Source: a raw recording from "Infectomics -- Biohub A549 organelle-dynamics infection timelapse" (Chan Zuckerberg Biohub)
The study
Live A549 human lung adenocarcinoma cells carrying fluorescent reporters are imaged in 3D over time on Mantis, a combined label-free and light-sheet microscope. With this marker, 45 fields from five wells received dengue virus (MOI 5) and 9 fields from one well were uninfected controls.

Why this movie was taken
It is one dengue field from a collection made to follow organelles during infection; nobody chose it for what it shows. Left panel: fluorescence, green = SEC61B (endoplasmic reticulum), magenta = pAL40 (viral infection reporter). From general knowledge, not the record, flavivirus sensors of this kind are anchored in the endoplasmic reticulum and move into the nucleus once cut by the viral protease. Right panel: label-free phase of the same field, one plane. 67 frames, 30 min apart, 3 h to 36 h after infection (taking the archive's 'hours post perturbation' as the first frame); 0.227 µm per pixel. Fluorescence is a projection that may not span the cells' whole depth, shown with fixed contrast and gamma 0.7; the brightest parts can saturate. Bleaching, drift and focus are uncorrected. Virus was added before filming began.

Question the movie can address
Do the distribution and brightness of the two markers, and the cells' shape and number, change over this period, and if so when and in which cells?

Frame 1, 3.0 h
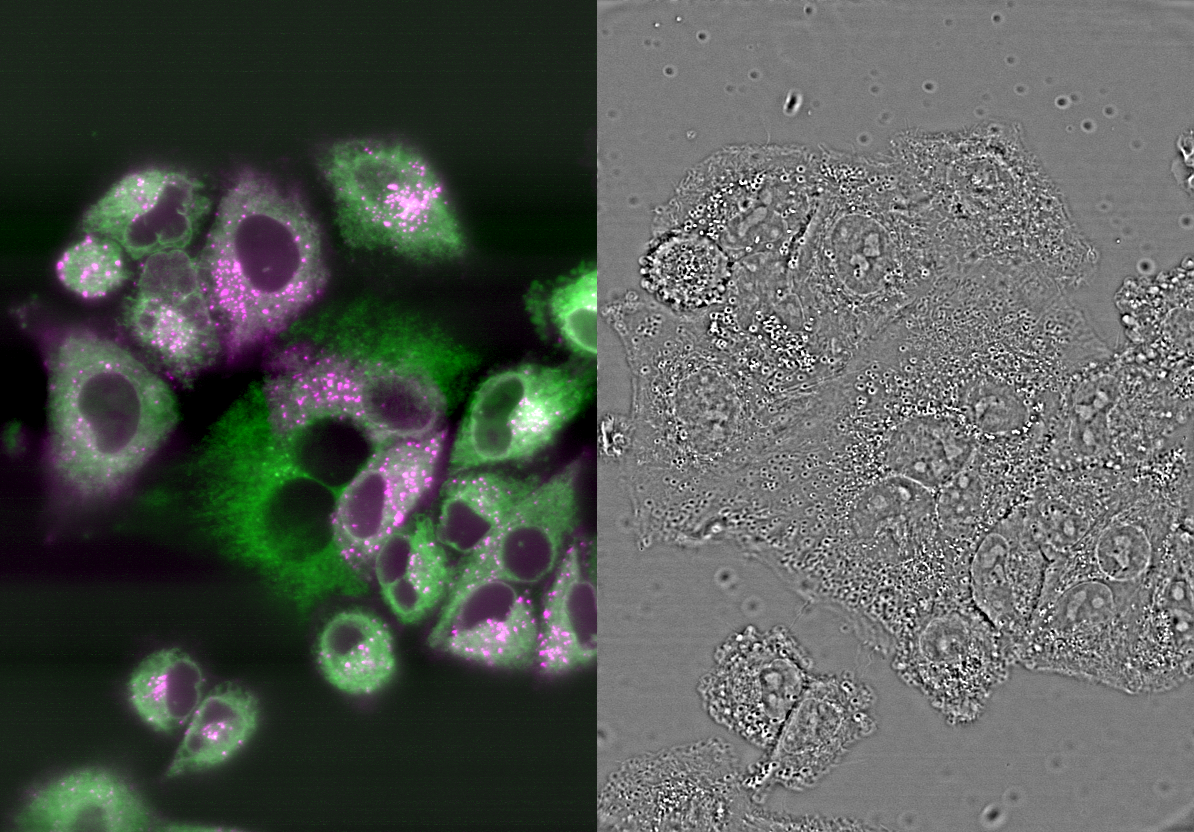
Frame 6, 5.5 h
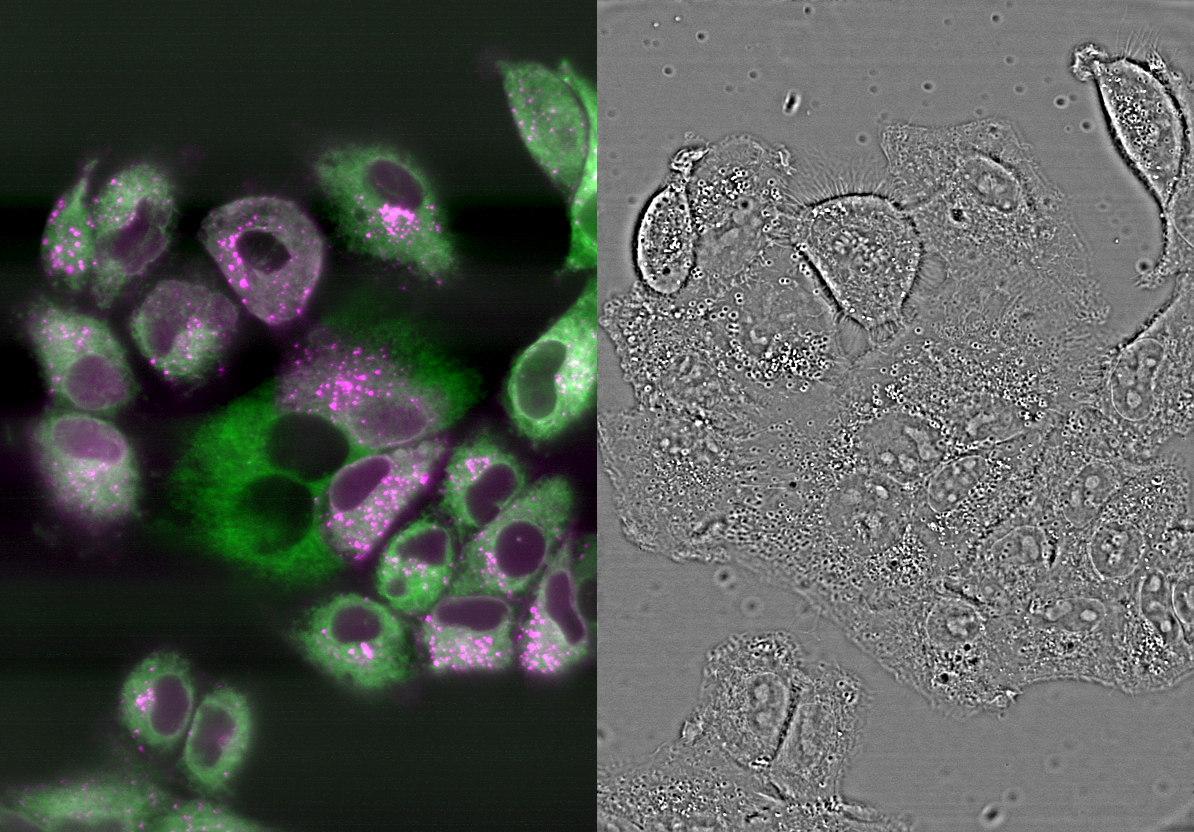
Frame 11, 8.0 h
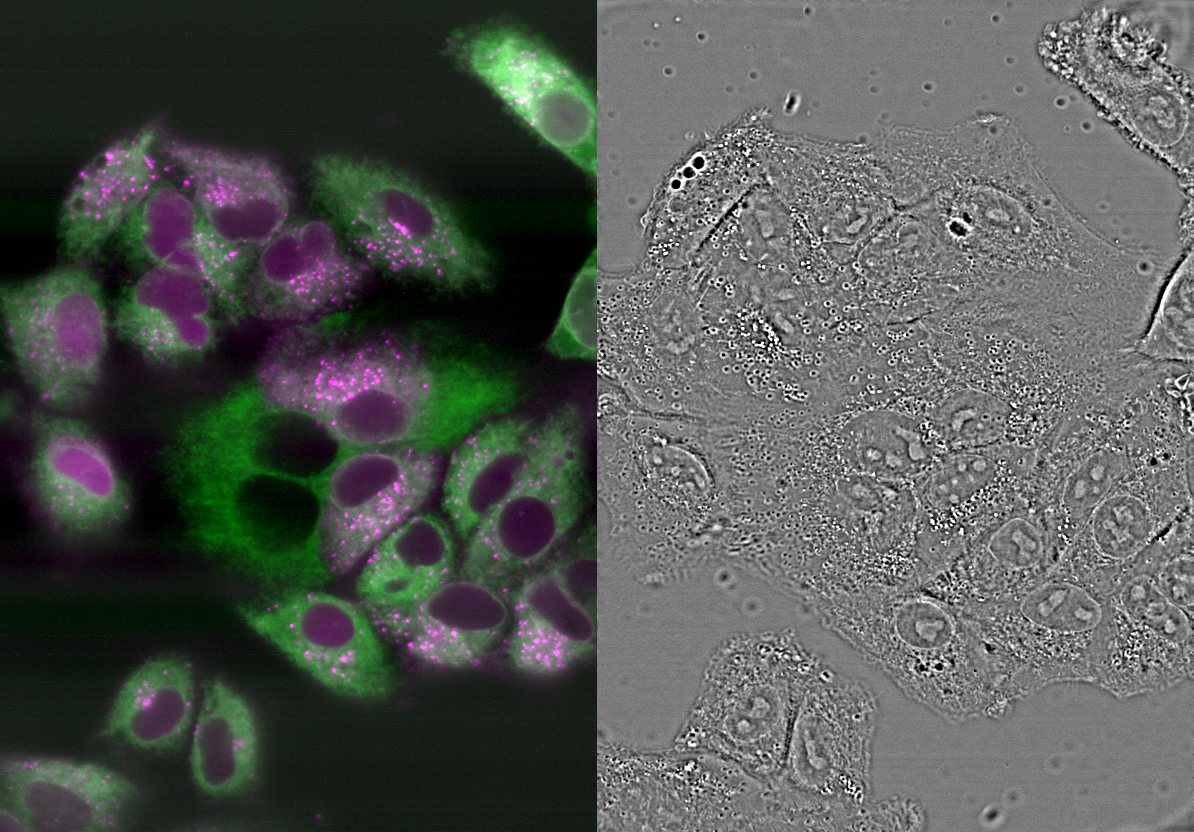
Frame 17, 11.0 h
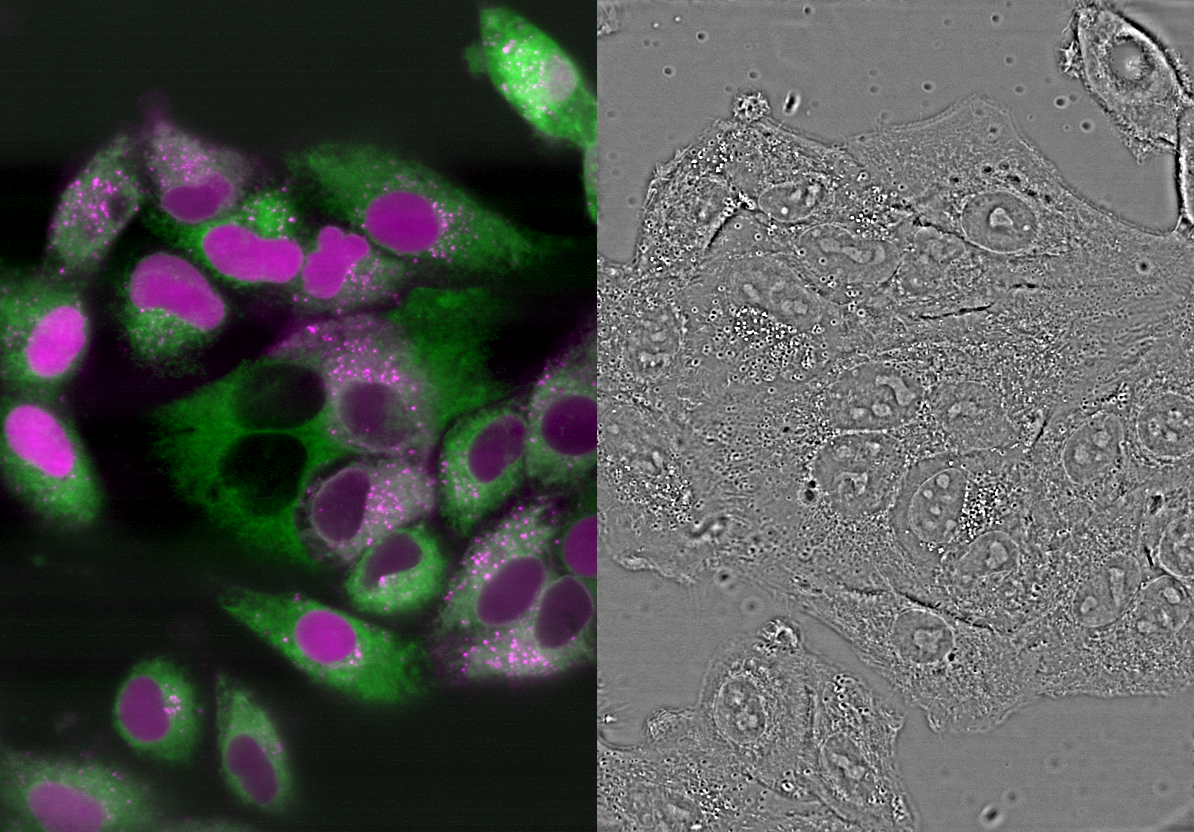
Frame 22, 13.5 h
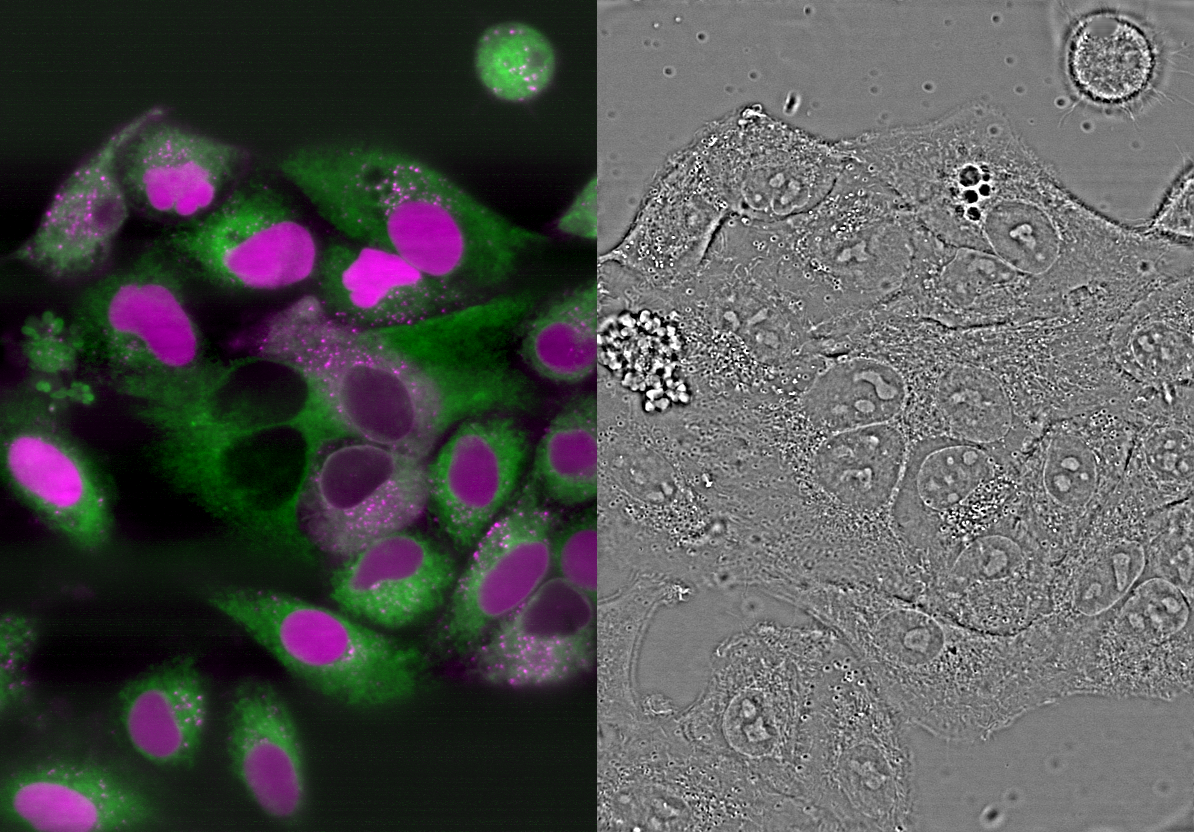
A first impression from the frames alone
One small lineage keeps its reporter out of the nucleus for 33 h among activated neighbours. Frames: both cells have plenty of pAL40. They divide (about 16 h and 21 h), their four daughters reseal dim nuclei, and all survive to the end while most reporter-bearing neighbours activate and many die. Knowledge: an ER-tethered protease sensor stays out of the nucleus without active viral protease. Inference: these cells escaped infection, restrict replication early, or carry a poorly cleaved reporter. Both mothers were adjacent and looked alike from the first frame, so they may share an inherited state rather than each escaping by chance.

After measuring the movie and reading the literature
Two neighbouring cells and daughters never show infection
In a dengue-exposed field where every other sensor-carrying cell in view had switched on its infection sensor by about 22 hours, two neighbouring cells and their four daughters stayed alive with it off until the film ended at 36 hours, most likely because they were never productively infected, though the film cannot say why or whether the two cells were related.

What cannot be tested comes first. This record contains no stain for virus or interferon response and no film of the founders' birth, so neither infection status nor kinship is known. The claim kept is therefore narrow: in one field, 2 of 19 sensor-bearing founders and all 4 of their daughters never fill their nuclei with pAL40 before 36 h.

The two cells sit together beside a binucleate cell that carries almost no sensor. One divides at about 16 h, the other at about 21 h, and the four daughters are present at the end with dim nuclei and a bright nuclear rim. At 22.5 h every other pAL40 nucleus in view is filled; I did not track each of those founders separately.

Nuclear pAL40 in the families stays between about 18 and 50 units. An adjacent cell measured identically climbs from about 25 to 117, then fragments. Nucleus-to-cytoplasm ratios are 0.20 to 0.80 in the families, 0.25 to 0.68 in uninfected cells and 16 to 31 in four activated neighbours. Two daughters finish above the sampled controls because their cytoplasm fades over a flat nucleus; slight cleavage is not excluded. The images are projections with uncorrected bleaching, but neighbours in the same frames fill brightly, so projection or fading could alter the ratio and not create the contrast.

In four other dengue wells I found one similar cell, at the edge of B4; filled to unfilled objects at the end were 9/0, 14/0, 26/0 and 25/1, against 14/4 here. The uninfected field had 0 of 29 filled.

The most likely explanation is escape from productive infection. Survival supports it weakly, because many activated cells also live and activated cells divide. ER-marker brightness overlaps and does not help. A sensor that is not cleaved is possible, since one confined to ER tubules escapes the dengue protease. Late activation is less likely: the slowest neighbour fills by about 22.5 h and the families show nothing for 13.5 h more.

The shared inherited state is not demonstrated. About 8% of founder pairs are as close, the pair was picked after the fact, and one founder's nearest neighbour activated. No other field shows such a pair. Locally low exposure would fit equally.

There is no source paper. The nearest work, a Zika sensor in A549, already describes surviving non-translocated neighbours; heritable interferon and susceptibility states are known elsewhere. What remains new is a quantified dengue example followed through division, a modest addition.

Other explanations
1. Reporter present but not cleaved (about 15%). For: a DENV-infected cell did not cleave a sensor confined to ER tubules (PMC12336820), and two daughters' final ratios exceed the sampled controls. Against: distribution looks normal, but that cannot exclude it; needs NS3 staining, which cannot be run.
2. Slow infection that would activate after 36 h (about 10%). For: timing is broad; the lower-right cell is dark at frame 28 and its daughter fills only by about frame 40. Against: no accumulation in the lineage for another 13.5 h.
3. Inherited state shared by A and B (about 15%, counted inside the best explanation). For: adjacent non-activators. Against: 14 of 171 founder pairs (8.2%) are at least as close, the pair was chosen after the fact, and B's nearest neighbour C (67 px) activated; 0 of 4 other fields has such a pair. Needs founder pedigree before frame 1 and all 45 fields; neither is available.
4. Artefact (<1%): neighbouring nuclei in the same frames and rows fill, some to saturation, while lineage nuclei are sharply outlined.

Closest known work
Nearest, PMC5850402 (opened, passages read): Zika NLS-GFP protease sensor in A549, live imaging; cells without nuclear GFP are scored uninfected and under 10% had died by 40 h, against about 80% of translocated cells. Same: cell line, sensor principle, surviving non-translocated neighbours. Left as new: dengue, and following two such cells through division into four still-unactivated daughters; the passages read do not follow lineages.
PMC9640912 (opened, passages read): ER-anchored dengue sensor in U2OS, translocation from about 8 h, half-maximum about 14 h; 23 infected cells quantified, non-responders not described in the passages read.
PMC12336820 (opened, passages read): ER location and cleavage motif change cleavage; supports reporter failure.
PMC9910831 (opened, passages read): transiently heritable interferon-responder fate, neighbouring responders assumed to be sisters; poly(I:C) in mouse fibroblasts.
PMC13307960 (preprint, opened, passages read): heritable states set Listeria susceptibility; cites 'Lineage memory shapes viral resistance barriers in human skin' (bioRxiv 2025.06.27.661951), which I could not find or open.

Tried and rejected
SEC61B as an independent infection readout: ranges overlap. Late ratio rise as activation: nuclear signal flat while cytoplasm fades, though slight cleavage is not excluded. Survival or division as proof of no infection: many activated cells survive and some divide. First automatic detector: 1-3 false positives in early control frames, 0 at frames 44-67, so only late counts are used. Pair proximity: 14 of 171, post hoc, not decisive. Not possible here: viral staining, founder pedigree, clustering over all 45 dengue fields.

